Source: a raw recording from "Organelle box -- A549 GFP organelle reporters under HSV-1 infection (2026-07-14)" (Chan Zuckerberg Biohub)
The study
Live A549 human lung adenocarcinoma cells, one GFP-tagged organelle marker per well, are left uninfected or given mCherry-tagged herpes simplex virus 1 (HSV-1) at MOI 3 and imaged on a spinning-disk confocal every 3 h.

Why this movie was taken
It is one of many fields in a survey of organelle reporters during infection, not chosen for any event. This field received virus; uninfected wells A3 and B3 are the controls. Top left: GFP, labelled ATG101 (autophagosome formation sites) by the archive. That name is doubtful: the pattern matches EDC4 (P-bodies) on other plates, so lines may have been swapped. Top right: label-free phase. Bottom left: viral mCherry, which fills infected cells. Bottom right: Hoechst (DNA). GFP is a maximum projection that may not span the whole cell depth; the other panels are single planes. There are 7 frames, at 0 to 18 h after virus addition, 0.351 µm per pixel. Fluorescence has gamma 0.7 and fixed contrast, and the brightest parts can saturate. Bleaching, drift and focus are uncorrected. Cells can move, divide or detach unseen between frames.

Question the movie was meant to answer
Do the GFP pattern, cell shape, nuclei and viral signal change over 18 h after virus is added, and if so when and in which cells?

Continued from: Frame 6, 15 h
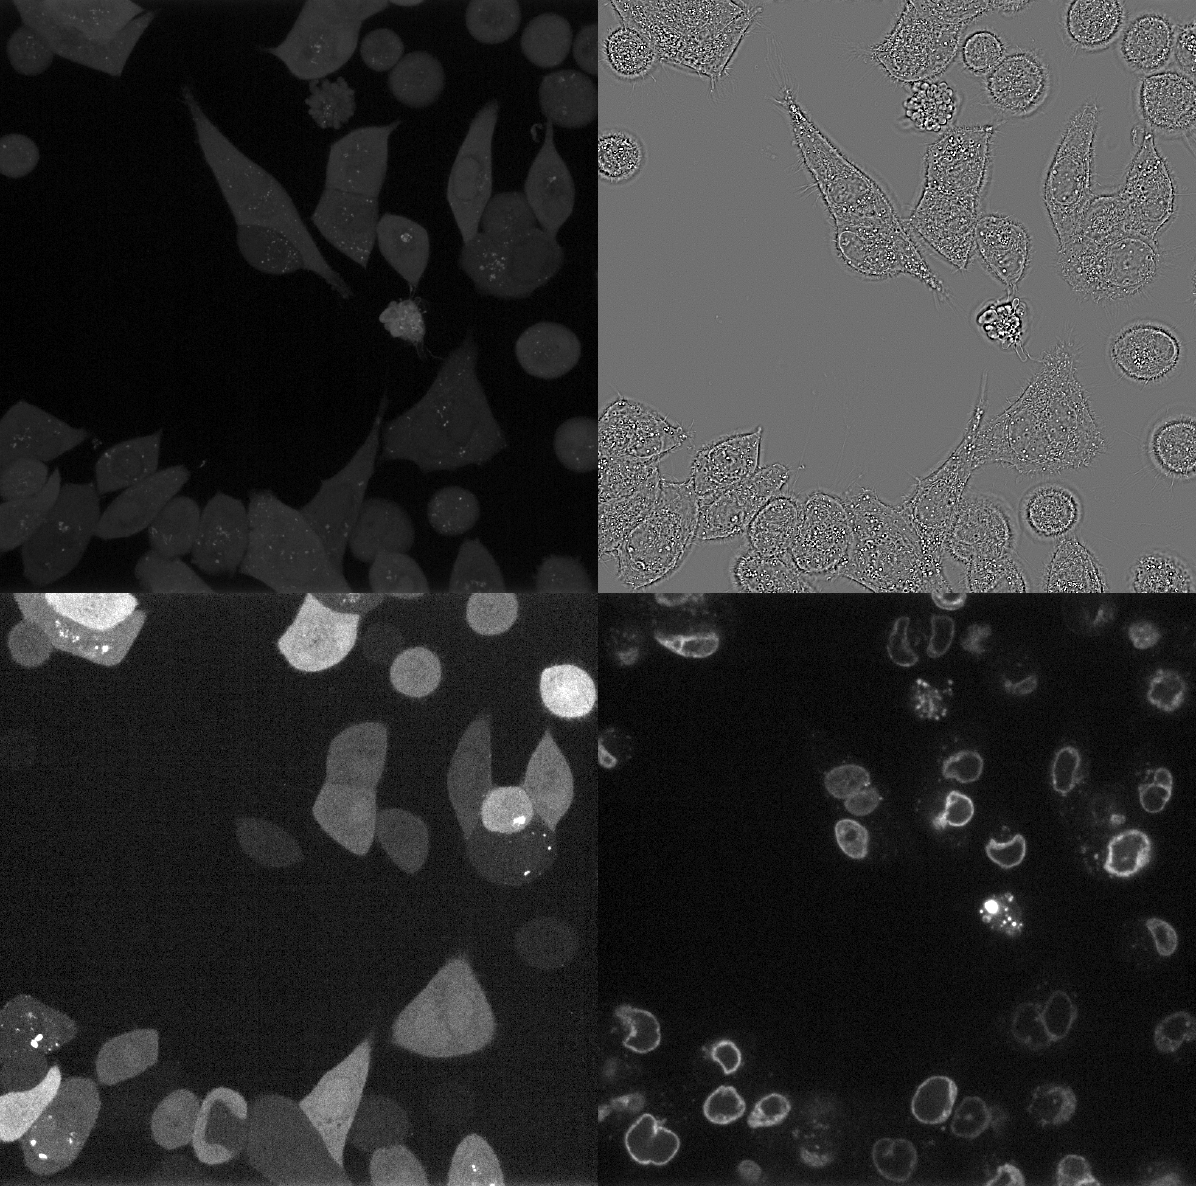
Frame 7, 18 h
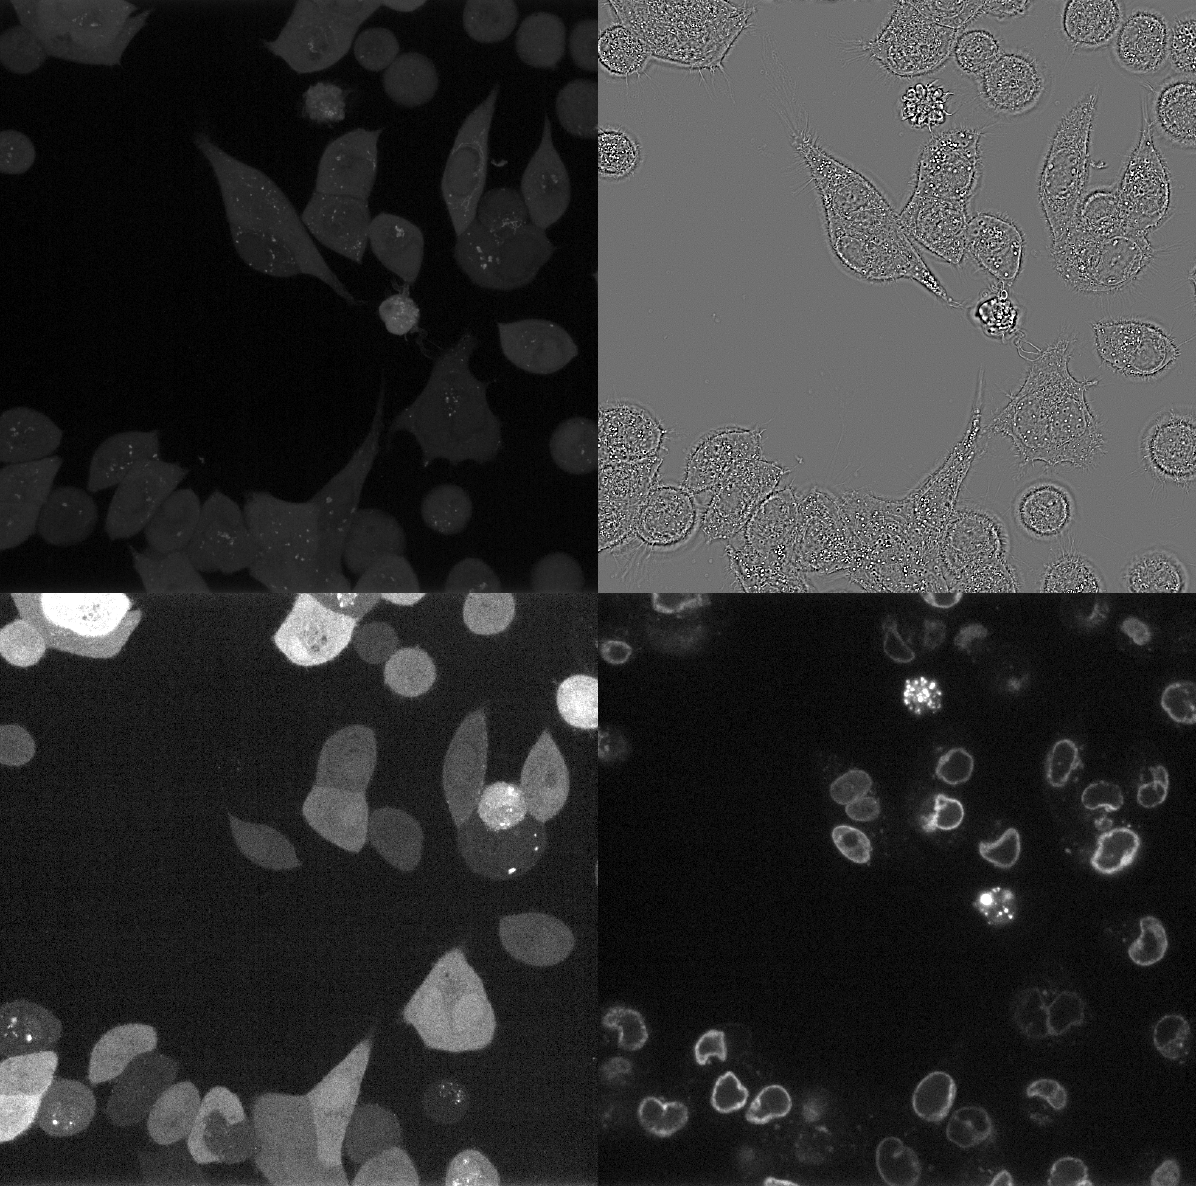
Recruitment has nearly run its course, and infection now mainly deepens in cells that were already positive: mCherry-positive cells, nearly forty, make up about 90% of the cell-covered area, with no visible wholesale lysis. The round cell at the field's left edge, barely detectable at 15 h, is now clearly positive. The right-edge cell with the hollowed nucleus still shows no mCherry. The isolated round cell beside the binucleate one brightens while re-spreading into a leaf shape, so infected cells still rebuild adhesions. The binucleate cell brightens but draws in, leaving spiky edges, and its GFP puncta gather between its nuclei.

GFP threads now wind around the nucleus of the spindle-shaped cell and appear in or over the bright round cell on the flat, punctate one, cells that lacked obvious threads at 15 h, while the flat cell keeps coarse clumps. The structures are thus being reshaped at different times in different cells rather than lost wholesale.

Intense mCherry spots have disappeared from the upper-left flat cell, but its nucleus has also left the focal plane, so the spots may simply be out of view. They have multiplied in the bright round cell and appeared in a late-expressing round cell below the binucleate one, suggesting mobile vesicles or remodelled aggregates.

The long cell stays mCherry-negative with filled nuclei yet retracts its upper end, so retraction does not require detectable viral expression. The second apoptotic cell's DNA has condensed into bright beads, while the first has compacted.

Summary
HSV-1 takes over these A549 cells at different speeds. From other work, viral DNA replicates in nuclear compartments that displace host chromatin, while viral proteins accumulate; mCherry reports that protein output, not entry. At 0 h the cells were spread, with filled nuclei and no mCherry. The sheet stopped expanding by 3 h and then contracted from 59% cover at 3 h to 44% at 6 h and 33% at 9 h, while uninfected fields grew to about 90% or more by 18 h. Contraction came mostly before detectable mCherry, which appeared in two cells at 6 h, about fifteen at 9 h, twenty-five at 12 h and nearly forty at 15–18 h. The 9 h wave probably reflects the original inoculum; cells first positive later could also be secondary infections, since in fibroblasts later onset peaks at 8 and 11 h were attributed to spread (PMC6570482). From 9 h, Hoechst became confined to rims or crescents in many nuclei. GFP puncta persisted, but from 12 h some cells formed threads or clumps. Several infected cells re-spread at 12–18 h. Two mCherry-negative cells died, apparently by apoptosis, but no wholesale lysis occurred.

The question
Largely answered. Viral signal: absent at 0–3 h, in two cells at 6 h, widespread from 9 h, and in about 90% of the cell-covered area at 18 h. Nuclei: hollow in 8 of 31 measured at 9 h and more than half from 12 h, mainly in cells that are positive or later become so; uninfected fields show at most one at any time. Shape: contraction by 6 h is shared by other virus-treated fields and absent from uninfected ones, so it goes with virus exposure, although the still-negative long cell also retracts. Mitotic figures occur in uninfected fields, but none was recognised here. GFP: diffuse signal falls by about a third, whereas uninfected fields lose at most about 12%, so bleaching alone is unlikely and host shutoff is a candidate; the early thinning of puncta also occurs without virus. Threads at 12–18 h were seen only in virus-treated fields. Marker identity remains uncertain. The two deaths cannot be assigned to infection, particularly as one cell's nucleus was lumpy from 3 h.

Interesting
1. GFP puncta gave way to threads in three cells at 12 h and in others at 18 h; in the flat cell and the long cell's partner they had gone by 15 h. Similar threads occur in two other virus-treated fields, one in another well, but were not found in the uninfected fields examined at 12 h. They could be tubulated membrane, particles on microtubules or motion smeared by projection. I am confident of the shape, not its nature. Test: fast single-plane imaging, nocodazole, and staining for EDC4, ATG101 and tubulin.

2. Chromatin margination and mCherry did not keep a fixed order. Rims came first in the binucleate cell (9 h against 12 h), and a right-edge cell was hollow at 15–18 h without mCherry; both appeared within one interval in the flat, spindle and two round cells; the long cell's partner turned on with a filled nucleus. Nuclear shape may therefore reveal some infections earlier than the reporter. Test: ICP8 staining, or viral DNA labelling with and without a polymerase inhibitor, with faster imaging.

3. Intense mCherry spots appear from 9 h in some cells and later change in number and position, partly because cells shift through the focal plane. They could be lysosomal mCherry, aggregates or engulfed infected-cell material. The spots are clear, their identity unknown. Test: z-stacks with LAMP1 and capsid staining.

